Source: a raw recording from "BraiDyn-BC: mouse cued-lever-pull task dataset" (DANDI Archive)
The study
A shared dataset of 25 water-restricted, head-fixed mice imaged over 15 sessions while learning to pull a lever with the right forelimb within 1 s of a tone and hold it for water. Rest and sensory stimulation were also recorded.

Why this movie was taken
It is one excerpt of many, not chosen for its content, from training day 7 (66 of 124 trials rewarded) in an awake male VGluT1-Cre::Ai162 mouse, VG1-GC#124, 110 days old. GCaMP6s in excitatory neurons reports population calcium activity, not single cells, through the intact skull. Olfactory bulbs top, visual cortex bottom, left hemisphere left. Left panel: blue-excited fluorescence, fixed contrast. Right panel: blue minus violet dF/F against each pixel's 25th percentile in the clip, -5.0% (black) to +17.6% (white); some blood-flow signal remains on vessels. The clip runs 0 to 59.4 s in 199 frames, about 0.3 s apart, each averaging 9 raw frames, so faster changes are blurred. Motion-corrected by the authors; no bleaching correction. Scale not recorded. Tones followed by successful pulls: 3.9 and 44.4 s; water: 4.3 and 44.8 s. Many other pulling and licking bouts occur outside these trials.

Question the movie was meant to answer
How does activity across the dorsal cortex relate to the tone, lever pulls, licking, water and body movement, if at all?

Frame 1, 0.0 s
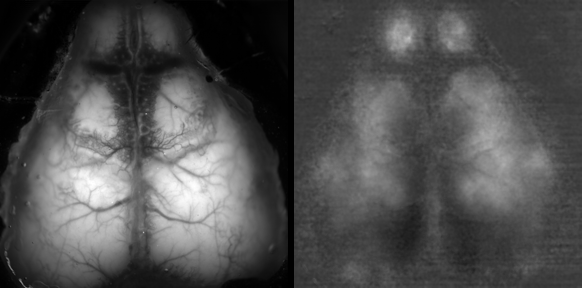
The excitatory neurons of the whole dorsal cortex are being read out together. When they fire, calcium enters and GCaMP6s brightens, so each patch sums many cell bodies, dendrites and axons, probably weighted toward superficial layers, and lags spiking by some hundreds of milliseconds. Behind the olfactory bulbs lie the frontal and motor areas, then somatosensory cortex laterally, with retrosplenial cortex along the midline and visual cortex at the back. Callosal axons and shared thalamic and neuromodulatory input normally tie the two hemispheres together. For a right-forelimb pull, left motor and forelimb somatosensory cortex would be expected to contribute most, while licking and body movement usually engage both sides widely. The test is whether tone, pull and water each add something separable from that movement-related activity.

Almost four seconds before the first rewarded tone, the cortex is already active. Frontal-motor and somatosensory territories stand moderately above baseline on both sides, somewhat more on the right, while retrosplenial and medial visual cortex sit at or below it. Both bulbs are clearly raised, possibly through sniffing. The event record shows the lever being pulled and the spout licked as the clip opens, so this is probably the tail of an unrewarded pull-and-lick bout. Its right-sided bias is not what a purely contralateral right-forelimb signal would give. The faint stripe over the midline sinus is probably residual blood signal.

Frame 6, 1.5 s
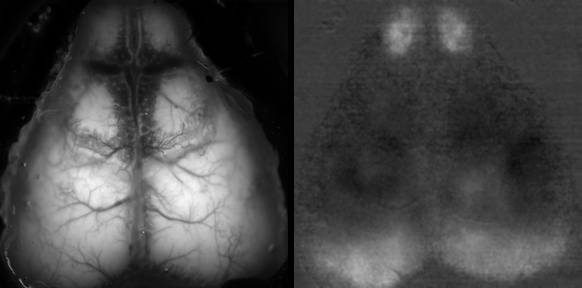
The sensorimotor cortex switches off while visual cortex switches on, all before the first tone, so neither change can be a response to it. Frontal-motor and somatosensory activity holds or strengthens slightly at 0.3 s, mainly on the right, then falls within about a second to or below baseline. That decay follows the end of a recorded lever pull at 0.4 s and suits excitatory firing stopping and GCaMP6s calcium clearing. The last patch to fade lies in right posteromedial somatosensory cortex, probably the hindlimb-trunk region, hinting at input from the left body. The darkest lateral areas may also include imperfectly removed blood absorption after the activity.

Visual cortex begins rising on the left by 0.9 s and is bilaterally active at 1.2 and 1.5 s. It comes on about half a second to a second after the pull ends, so it is not driven by the lever movement itself; a change of brain state, eye movement or visual input as the bout closes is possible. The bulbs peak near 0.6 s and stay high as sensorimotor cortex falls, so they are not simply following the same drive.

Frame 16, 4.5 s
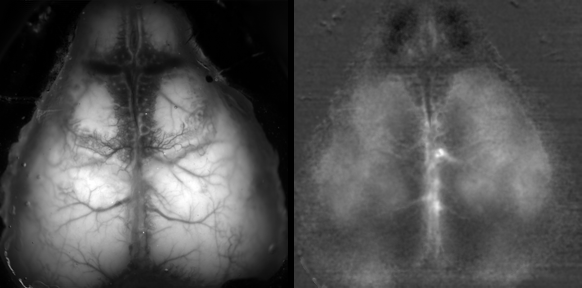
The cortex runs two different programmes here: a focal one before the tone and a broad one with the movement. Visual activity fades by 3.0 s, and the bulbs drop below baseline. A spot in right posterolateral somatosensory cortex, probably barrel cortex, appears at 2.4 s, its left partner by 3.0 s, and both strengthen through 3.9 s, more on the right. Fainter paired medial frontal patches accompany them. In other mice whisker input excites whisker sensory and motor cortex together [PMC8285666], so whisking or whisker contact is a likely cause. Starting before 3.9 s, it cannot be a tone response, and the body is nearly still, with movement about a tenth of the session average.

Broad activation appears at 4.2 s, together with the first recorded lick contact at 4.1 s and pull at 4.2 s, and before water at 4.3 s, so water did not start it. By 4.5 s frontal-motor and somatosensory cortex are active on both sides, with retrosplenial and visual cortex less engaged. Tone, pull and licking begin within about 0.3 s, so tone has no separable share. The left hemisphere shows no advantage for the right-forelimb pull; right forelimb cortex is the stronger. The sharp glow along the midline sinus and its veins is not neuronal; it starts with the lick and pull, reflects blood or out-of-plane movement, and may inflate nearby signal.

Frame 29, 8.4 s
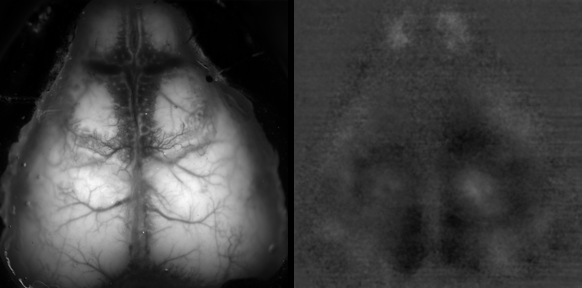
The cortex moves from broad activation around the reward to a second, more focal sensorimotor episode, then quiets. By 5.1 s activity has contracted to lateral frontal and somatosensory cortex, strongest in a right-sided patch that is probably forelimb cortex, while lateral visual cortex falls below baseline. The forelimb patch weakens only a little by 5.7 s. The midline vessel glow has faded to under a third of its peak by 5.1 s although licking continues, so it marks the start of the bout. It brightens along the vessels, as blood leaving them or an out-of-plane movement would, not as a sideways shift.

From 6.0 s, well after water, paired posteromedial somatosensory patches, probably hindlimb-trunk cortex, become the strongest signal, peaking at 6.3 to 6.9 s. Their delay argues against a direct tone response; they rise within the recorded licking (to 7.6 s) and lever bout, so limb or trunk movement with returning sensory input is likelier. They decline through 7.8 s as licking ends, the right lasting longest, as it did at 1.5 s. The bulbs rise alongside them, perhaps through sniffing, and outlast most of the cortical activity. Small posterolateral patches appear by 7.2 s, clearer on the left, cause uncertain. By 8.4 s retrosplenial and right medial motor cortex lie below baseline, although the record still counts this as one lever bout, so an ongoing bout does not by itself keep the cortex active.

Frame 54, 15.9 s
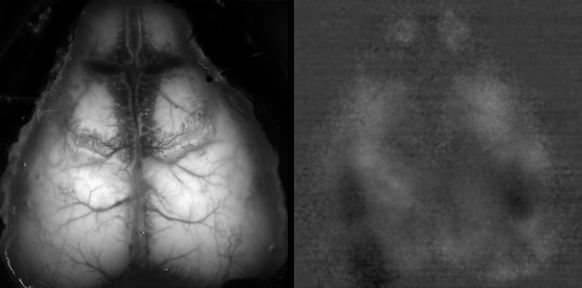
Without any rewarded tone or water, the cortex repeats the broad-then-lateral sequence seen around the first reward, so that sequence does not require reward. The record lists no failed tone here, and each activation begins with licking. At 9.0 s the midline vessel glow returns with a lick bout (9.1 to 9.6 s) late in a lever bout; sensorimotor cortex activates on both sides at 9.3 s, more on the left, as a right-limb movement might produce, and by 10.8 s most of it is at or below baseline.

The glow returns at 11.7 s with the next licks (11.8 to 12.9 s), and frontal-motor cortex is broadly active by 12.0 s, before a pull recorded at 12.3 s. By 13.5 s activity has shifted to lateral frontal and anterolateral somatosensory cortex, probably including mouth areas, which suits the licking just ended. Lateral visual cortex stays well below baseline through 14.7 s, from reduced firing or uncorrected blood absorption.

Lateral sensorimotor cortex is also low at 14.7 s while medial cortex is spared. A third, brief lick and pull at 15.2 to 15.7 s brings the glow and a small frontal-motor and lateral somatosensory activation, still visible at 15.9 s. The bulbs dip at 10.8 to 11.7 s and briefly at 15.3 s, then recover after each activation, so they lag motor cortex.

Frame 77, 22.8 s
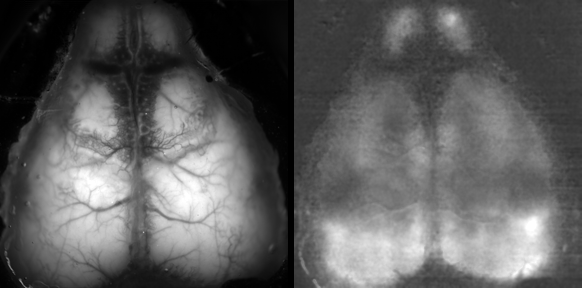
The cortex goes from a quiet sensorimotor state to the strongest visual activation so far, with no rewarded tone or water. By 17.1 and 18.3 s somatosensory cortex is far below baseline on both sides, probably from reduced firing plus uncorrected blood absorption. Small paired posterolateral somatosensory patches at 18.6 s, probably whisker cortex as before the first tone, and medial frontal cortex then lead a brief frontal-motor activation peaking at 19.2 s on both sides. It accompanies a recorded pull (18.8 s) and licks (19.1 s), with the midline vessel glow, and falls by 20.4 s.

At 21.6 s medial visual cortex and a right lateral visual patch rise weakly with paired medial frontal patches, probably secondary motor-cingulate cortex, while somatosensory cortex stays low. This precedes the next pull at 22.1 s and lick at 22.2 s, which bring a single-frame vessel glow and a moderate sensorimotor rise. Visual cortex then jumps about fourfold between 22.5 and 22.8 s, strong on both sides and brightest laterally on the right. So the weak visual start comes before the movement and the surge just after it. In other mouse work cingulate neurons project to visual cortex [PMC8787360], so arousal, eye movement or visual input could recruit both. By 22.8 s the midline has darkened again, so the glow cannot account for the surge. The bulbs rise after 19.2 s, dip below baseline at 21.0 s and recover, fitting changes in sniffing or arousal.

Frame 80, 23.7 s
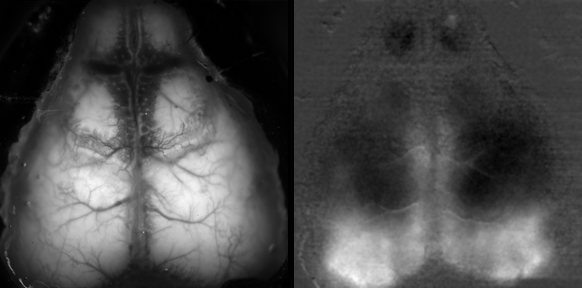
The posterior and midline network stays active while sensorimotor cortex shuts down, so the visual event does not depend on sustained sensorimotor activity. Visual cortex strengthens on both sides to a peak around 23.1 s, then declines only slightly, with the left lateral part now about as strong as the right. Somatosensory cortex and adjoining motor cortex fall from moderately active to well below baseline by 23.7 s, deepest on the right, probably through reduced firing plus uncorrected blood absorption.

A paired medial strip, from secondary motor-cingulate cortex back through retrosplenial cortex, remains above baseline. In other mouse work these areas are connected with visual cortex, so they probably share its drive, whether visual input, eye movement or a change of internal state. A uniform arousal increase fits poorly, since sensorimotor cortex moves the opposite way.

The bulbs collapse from high to below baseline in about 0.6 s, perhaps as sniffing stops. That is fast for GCaMP6s clearance alone, so blood or motion may contribute.

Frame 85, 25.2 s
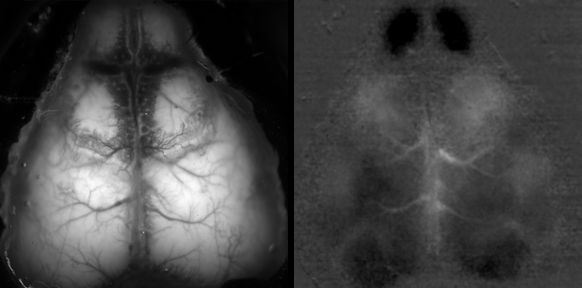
The visual and midline event ends, and a frontal-motor episode then begins without any rewarded tone or water. Visual cortex fades on both sides through 24.3 s and is below baseline by 24.9 s. A decline over about a second suits excitatory firing stopping and GCaMP6s calcium clearing. The undershoot probably adds uncorrected blood absorption after strong activity. The medial frontal-retrosplenial strip fades alongside it by 24.6 s, supporting a shared drive.

Somatosensory cortex is deepest around 24.0 s, especially on the right, then partly recovers. Between 24.9 and 25.2 s frontal-motor cortex rises modestly on both sides, more on the right, with faint lateral somatosensory patches. The midline vessel glow returns simultaneously, and both coincide with an unrewarded pull and lick recorded from 25.3 s, so the animal is starting a movement bout; the glow may inflate the rise.

The bulbs sink further by 24.6 s, to the bottom of the displayed range, and stay there even as motor cortex activates. Their fall preceded the vessel glow, making brief motion a weaker explanation than reduced bulb activity or blood absorption.

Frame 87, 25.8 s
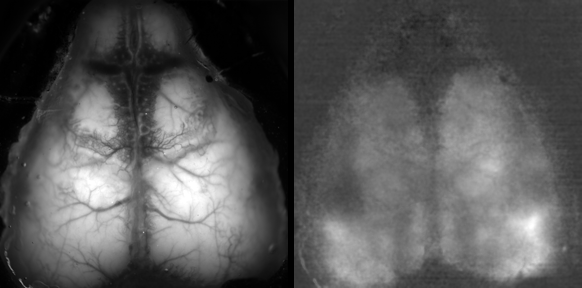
The cortex widens from a frontal-motor episode into activation of most of its dorsal surface, with visual cortex joining last and most strongly. At 25.5 s frontal-motor cortex has strengthened on both sides, more on the right, while visual and retrosplenial cortex are just rising from below baseline. By 25.8 s lateral visual cortex is brightest on both sides, peaking on the right, probably in higher visual areas. Motor cortex thus leads, the reverse of 22.8 s, so visual cortex has no fixed place in the sequence. Movement with accompanying arousal, or visual input caused by moving, could explain this; no rewarded tone or water does.

A right medial somatosensory patch, probably limb cortex, also rises, while left posterolateral somatosensory cortex stays low. The midline vessel glow disappears as visual activity grows, so brain movement is unlikely to produce that peak.

The bulbs return from very low to near baseline within 0.6 s, perhaps as sniffing resumes; this speed weakens the blood-absorption explanation for their dip.

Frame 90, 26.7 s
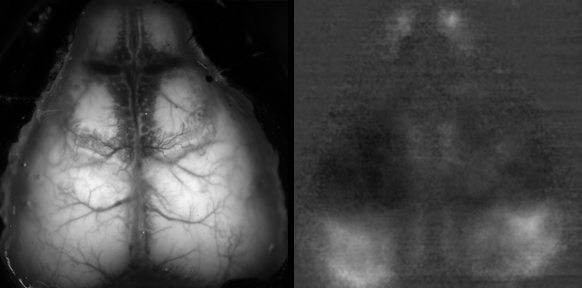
The widespread activation collapses from front to back, leaving visual cortex as the last active cortical territory, as in the earlier visual event. At 26.1 s visual cortex peaks on both sides, strongest in right lateral, probably higher visual areas, where the display saturates. As at 22.8 s, this peak comes under a second after a pull and lick (25.3 to 25.6 s), once the lever has been released. Two adjoining right medial somatosensory patches, probably forelimb and hindlimb cortex, sharpen alongside it. Their right bias suggests sensory input from left limbs rather than from the right paw that pulled.

Sensorimotor cortex then falls close to baseline by 26.4 s, with paired medial frontal patches fading more slowly, and somatosensory cortex is well below baseline by 26.7 s, deepest on the left. Visual cortex dims but remains active. So steep a fall probably combines reduced excitatory firing with blood absorption.

The bulbs surge to a peak near 26.4 s while sensorimotor cortex declines, again implying a delayed or separate drive, perhaps sniffing.

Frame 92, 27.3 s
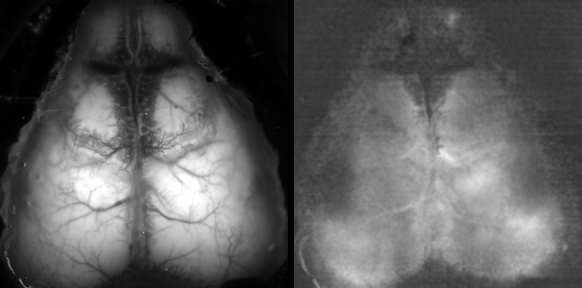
Sensorimotor cortex switches back on within about 0.6 s, before visual activity has cleared, so a second broad activation builds on the first. Frontal-motor cortex rises first on both sides at 27.0 s, while left somatosensory cortex is still low. By 27.3 s activity spans most of the dorsal surface, including retrosplenial cortex, and visual cortex, which had dimmed, brightens again. This repeats the motor-first order of 25.2 to 25.8 s. It begins with a recorded lever pull at 27.0 s and, unlike the preceding bouts, no lick contact, so licking is not required for broad activation.

The midline and its draining veins glow at the same time, more weakly than with most lick bouts and most sharply just right of the midline, so brain movement or blood change probably inflates the diffuse rise. The right medial somatosensory patch, probably hindlimb-trunk cortex, is broad and does not follow a vessel, making local excitatory firing likelier there; its recurrence fits renewed left-limb input. Left lateral somatosensory cortex, probably the barrel region, stays low, so recruitment is not uniform.

The bulbs fall towards baseline as motor cortex rises, the right fading last, again out of step.

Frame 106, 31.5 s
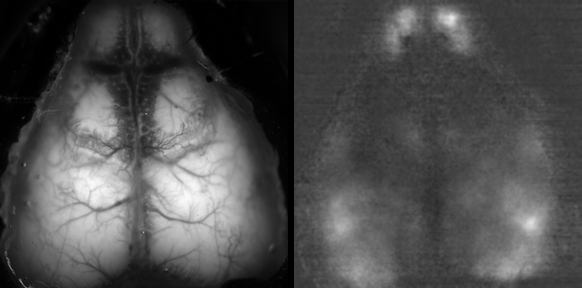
The cortex carries the broad activation to its widest extent, then contracts to a few sensory territories without any rewarded tone or water. The lever is being pulled throughout the broad phase (27.0 to 30.3 s). At 27.9 s right medial somatosensory cortex, probably hindlimb-trunk, and right lateral visual cortex are strongest, while lateral somatosensory areas lag until about 28.8 s. Frontal-motor cortex fades by 28.2 s, then peaks again at 28.8 s with a short lick bout (28.7 s). Right somatosensory activity spreads forward and sideways, perhaps into forelimb cortex, and still dominates at 29.4 s as frontal cortex fades again. Limb input while the pull continues would fit; the right bias suggests the left limbs also contribute. It persists after the midline vessel glow weakens, so motion cannot fully explain it.

As the pull ends, paired posterolateral spots, posterior visual cortex and faint medial frontal patches remain at 30.9 s; the spots peak at 31.2 s and persist at 31.5 s. They lie clearly behind the whisker-cortex spots that preceded the first tone, and the right one sits where lateral visual cortex peaked at 22.8 and 26.1 s. Lateral higher visual cortex is therefore likelier than barrel cortex, with posterior parietal or auditory cortex possible.

The bulbs rise by 27.9 s and stay high; they were low during the earlier pre-tone spots, again pointing to a different state.

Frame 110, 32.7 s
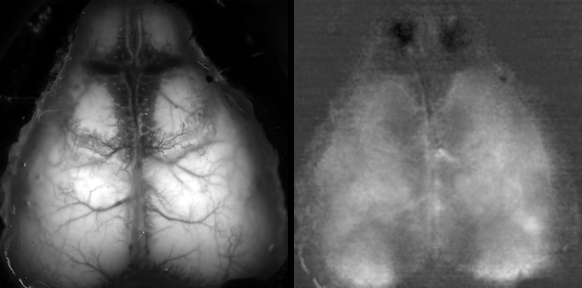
The cortex moves from a quiet posterior state into another broad activation, without any rewarded tone or water. The paired posterolateral spots weaken through 32.1 s, although the right persists, and posterior visual cortex stays active. By 32.4 s the midline sinus and its draining veins glow sharply while sensorimotor cortex rises on both sides, as a lick bout and a lever bout begin together at 32.3 s. The vessels then fade by 32.7 s as frontal-motor and somatosensory cortex strengthens, slightly more on the right. This divergence favours excitatory firing for the later rise. The glow follows the vessels rather than the edges a sideways shift would produce, so blood leaving them or an out-of-plane movement at bout onset is likelier.

Recruitment is uneven, with medial frontal and medial visual areas weaker than lateral sensorimotor and posterior visual cortex.

The bulbs collapse first, largely by 31.8 s, and remain low. A bulb fall also preceded motor activation at 25.2 s, so a breathing or sniffing change may accompany movement preparation; high bulbs before the 22.2 s bout show it is not obligatory. So abrupt a drop exceeds expected GCaMP6s clearance, implying some blood or local-motion contribution.

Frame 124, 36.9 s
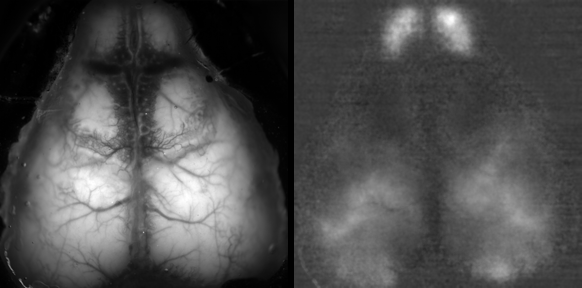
The cortex carries its broad sensorimotor activation to a peak, then shuts down from front to back, again without a rewarded tone or water. Both sides strengthen by 33.3 s, with medial frontal cortex still weaker, and peak at 33.9 s. By 34.2 s right posteromedial somatosensory cortex, probably hindlimb-trunk, is strongest, with a smaller left patch, perhaps forelimb cortex.

Frontal-motor cortex roughly halves by 34.8 s, within a second of the last lick contact at 34.0 s, and dips to baseline or just below by 36.3 s. Somatosensory cortex stays active about two seconds longer, while the record still shows a lever bout and body movement well above the session average. Its neurons are therefore probably still firing on limb or trunk input rather than just clearing calcium; here frontal-motor activity follows the licking and somatosensory activity follows the continuing movement. The two sides are nearly matched by 36.3 s, so this tail no longer favours left-body input. At 36.9 s it forms paired arcs reaching posterolaterally along the front of visual cortex, perhaps including posterior parietal and whisker areas. Posterior visual cortex weakens but persists; retrosplenial cortex is low.

The bulbs recover to baseline by 33.0 to 33.3 s and are high from 34.2 s, while motor cortex is still active, so their earlier dip did not track the whole motor episode.

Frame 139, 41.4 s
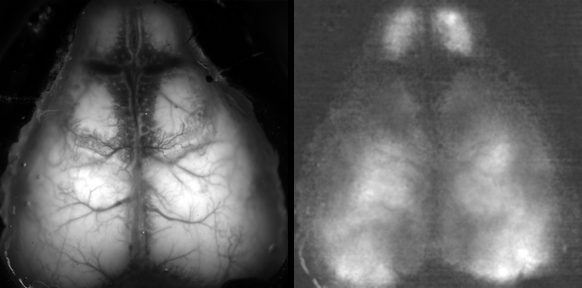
The cortex runs the same front-to-back cycle twice, about 3 s apart, with no rewarded tone or water. Each cycle starts with a brief lick bout (37.4 and 40.3 s) and a sharp midline vessel glow at 37.5 and 40.5 s, late in one long lever bout. Frontal-motor and somatosensory cortex are active on both sides at 37.8 s. Frontal cortex then drops to baseline by 39.3 s, while the paired posterolateral somatosensory arcs outlast it and are weaker but still visible at 39.9 s. Their return after a new motor episode suggests a recurring sensory tail rather than one chance event, and the lever bout still in progress could supply its limb input.

At 40.8 s frontal-motor cortex is active again, and a compact left posteromedial somatosensory patch, probably hindlimb-trunk cortex, is strongest, fitting right-limb input. By 41.4 s frontal cortex is fading, a right patch, probably forelimb cortex, has sharpened, and visual cortex is strongest on both sides, especially right lateral, under a second after licking and pulling stop. The midline is dark again, so the glow explains this posterior peak poorly.

The bulbs sink to a trough at the first motor peak and rise strongly about a second later, and are moderate at the second before rising by 41.4 s. They already weaken by 39.3 s, supporting a linked but delayed drive, perhaps a sniffing change around movement.

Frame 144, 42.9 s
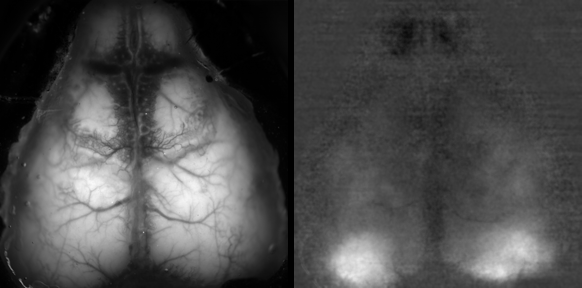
The cortex shuts down its sensorimotor activity and leaves visual cortex active almost alone, 1.5 s before the next rewarded tone. Somatosensory cortex fades on both sides over about a second, suiting excitatory firing stopping and GCaMP6s calcium clearing. The right patch, probably forelimb cortex, is still distinct at 42.3 s, then goes.

Visual cortex behaves differently: the right side peaks at 41.7 s and then eases, while the left brightens again into a compact patch that matches it by 42.9 s. Because neighbouring cortex has cleared meanwhile, visual neurons are probably still firing, through visual input, eye movement or an internal state. The mouse has stopped licking and pulling, and body movement from 42 s is about a tenth of the session average, so ongoing movement is an unlikely driver. Frontal cortex is near baseline and retrosplenial cortex has faded to about 2% above it, far below its level at 23.7 s, so visual cortex can stay active with little of that midline network, and their shared drive is not obligatory.

The bulbs peak near 41.4 s and collapse by 42.3 s, left before right, with motor cortex quiet. Their fall therefore need not coincide with motor activation, though it could precede movement, as before.

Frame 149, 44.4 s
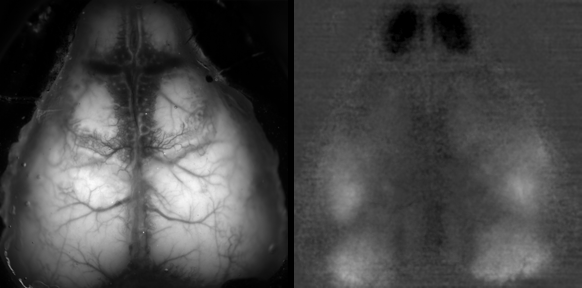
The cortex moves from a visual state to paired posterolateral activity before the tone, much as it did before the first rewarded trial. Visual activity fades unevenly over about 1.2 s, the right side dimming first, and steadies at a modest level by 44.4 s. The right posterolateral spot appears by 43.2 s and the left follows; both are clear by 44.1 s, with faint paired medial frontal patches that weaken by 44.4 s. Whisker sensory and motor cortex could account for this, probably through whisking. The spots return to the same places as before the first tone and a darker gap separates each from visual cortex, which supports the barrel label; they lie well in front of the pair seen at 31.5 s.

The spots precede the tone at 44.4 s, so they are not a response to it. Both tones in this clip have now followed them, in a still animal with no lick or pull recorded, which hints at a quiet waiting state. A similar small pair at 18.6 s came before an untoned pull, so expectation of the tone is not needed. The dark midline shows no movement-onset glow. The bulbs sink further, again low as at 3 s, perhaps with reduced sniffing.

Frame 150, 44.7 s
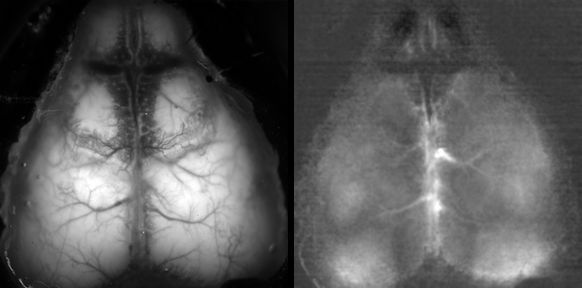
The mouse starts its rewarded pull and first licks, recorded at 44.7 s, and the cortex has only begun to activate, about 0.3 s after the tone and around water delivery. The midline sinus and its draining veins go from dark to sharply bright in one frame, too fast and too vessel-shaped for GCaMP6s in neurons. The same glow has accompanied most lick onsets in this clip, so it marks the start of the orofacial movement; blood leaving the vessels or an out-of-plane shift of the brain could cause it.

Frontal-motor and lateral somatosensory cortex rise modestly and nearly evenly on both sides, again without a left advantage for the right forelimb. Excitatory firing may be starting, but the glow's cause could supply part of so diffuse a rise, and tone, pull and licking cannot be separated. The posterolateral spots blur into this rise, and visual cortex stays active and strengthens on both sides.

The bulbs recover partly but remain below baseline; vessel outlines between them make a purely neural recovery uncertain.

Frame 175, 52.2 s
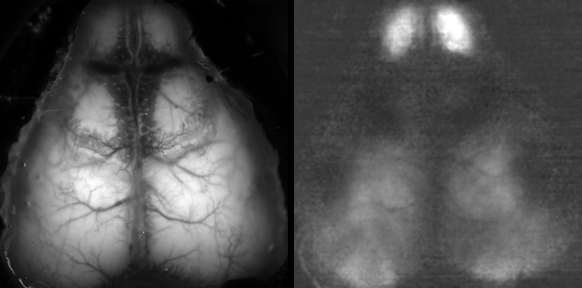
The cortex follows the reward with about seven seconds of waxing and waning sensorimotor activity that outlasts any tone-locked response and keeps company with licking (44.7 to 47.5 and 49.9 to 50.8 s), further pulls (48.4 and 50.3 to 52.4 s) and, at 46 to 48 s, the strongest body movement of the clip. By 45.9 s, 1.1 s after water, paired posteromedial somatosensory patches, probably hindlimb-trunk cortex, are strongest, the left more compact. The first reward was followed by similar patches over a second later, so this timing is not fixed to reward and limb or trunk feedback remains likelier. Lateral frontal cortex stays active while medial motor cortex is weak, which suits the recorded licking.

At 47.1 s activity broadens again; at 48.6 s it concentrates in right, probably forelimb, cortex, nearly three times the left, although the right paw is pulling. That points to left-limb bracing or movement rather than a contralateral pull signal. The midline is mostly dark by then, so motion explains this patch poorly. Frontal cortex falls to baseline by 49.2 s, returns with the second lick bout, and sinks to or below baseline by 52.2 s, while somatosensory and posterior visual cortex persist to the end of the pull, repeating the sensory tail.

The bulbs are already high at 47.1 and 51.0 s with frontal cortex active, weakening any simple alternation, and are brightest around 52.2 s, perhaps through sniffing.

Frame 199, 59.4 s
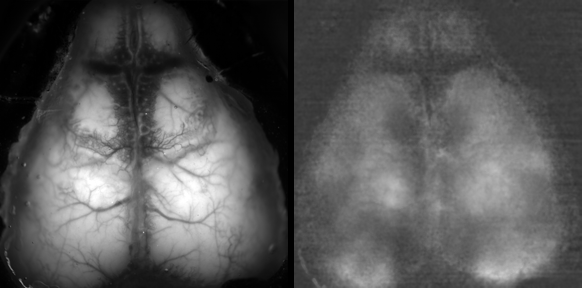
The cortex runs two more broad activations, about five seconds apart, with no rewarded tone or water. Each starts with unrewarded licking and pulling, recorded from 54.0 and 58.5 s, and the midline vessel glow. From a low state at 53.4 s, frontal-motor and somatosensory cortex are active on both sides by 54.6 s. A compact left posteromedial patch, probably hindlimb-trunk cortex, stands out, fitting right-limb input. It follows no vessel and persists at 55.8 s, after the midline darkens and frontal cortex fades, so local firing and the sensory tail are again supported.

By 58.2 s only paired posterolateral spots, at the whisker-cortex position, and posterior visual patches remain, with the bulbs far below baseline; broad activation returns by 58.8 s and by 59.4 s is strongest in limb somatosensory and right posterior visual cortex. Spots at this position have now preceded broad activation four times (3.9, 18.6, 44.1 and 58.2 s), twice without a rewarded tone. They therefore suit quiet whisking before movement better than tone expectation; most bouts begin without them. Across the clip, frontal-motor cortex rises with every recorded lick bout and limb somatosensory cortex follows body movement closely; tone and reward add nothing clearly separable.

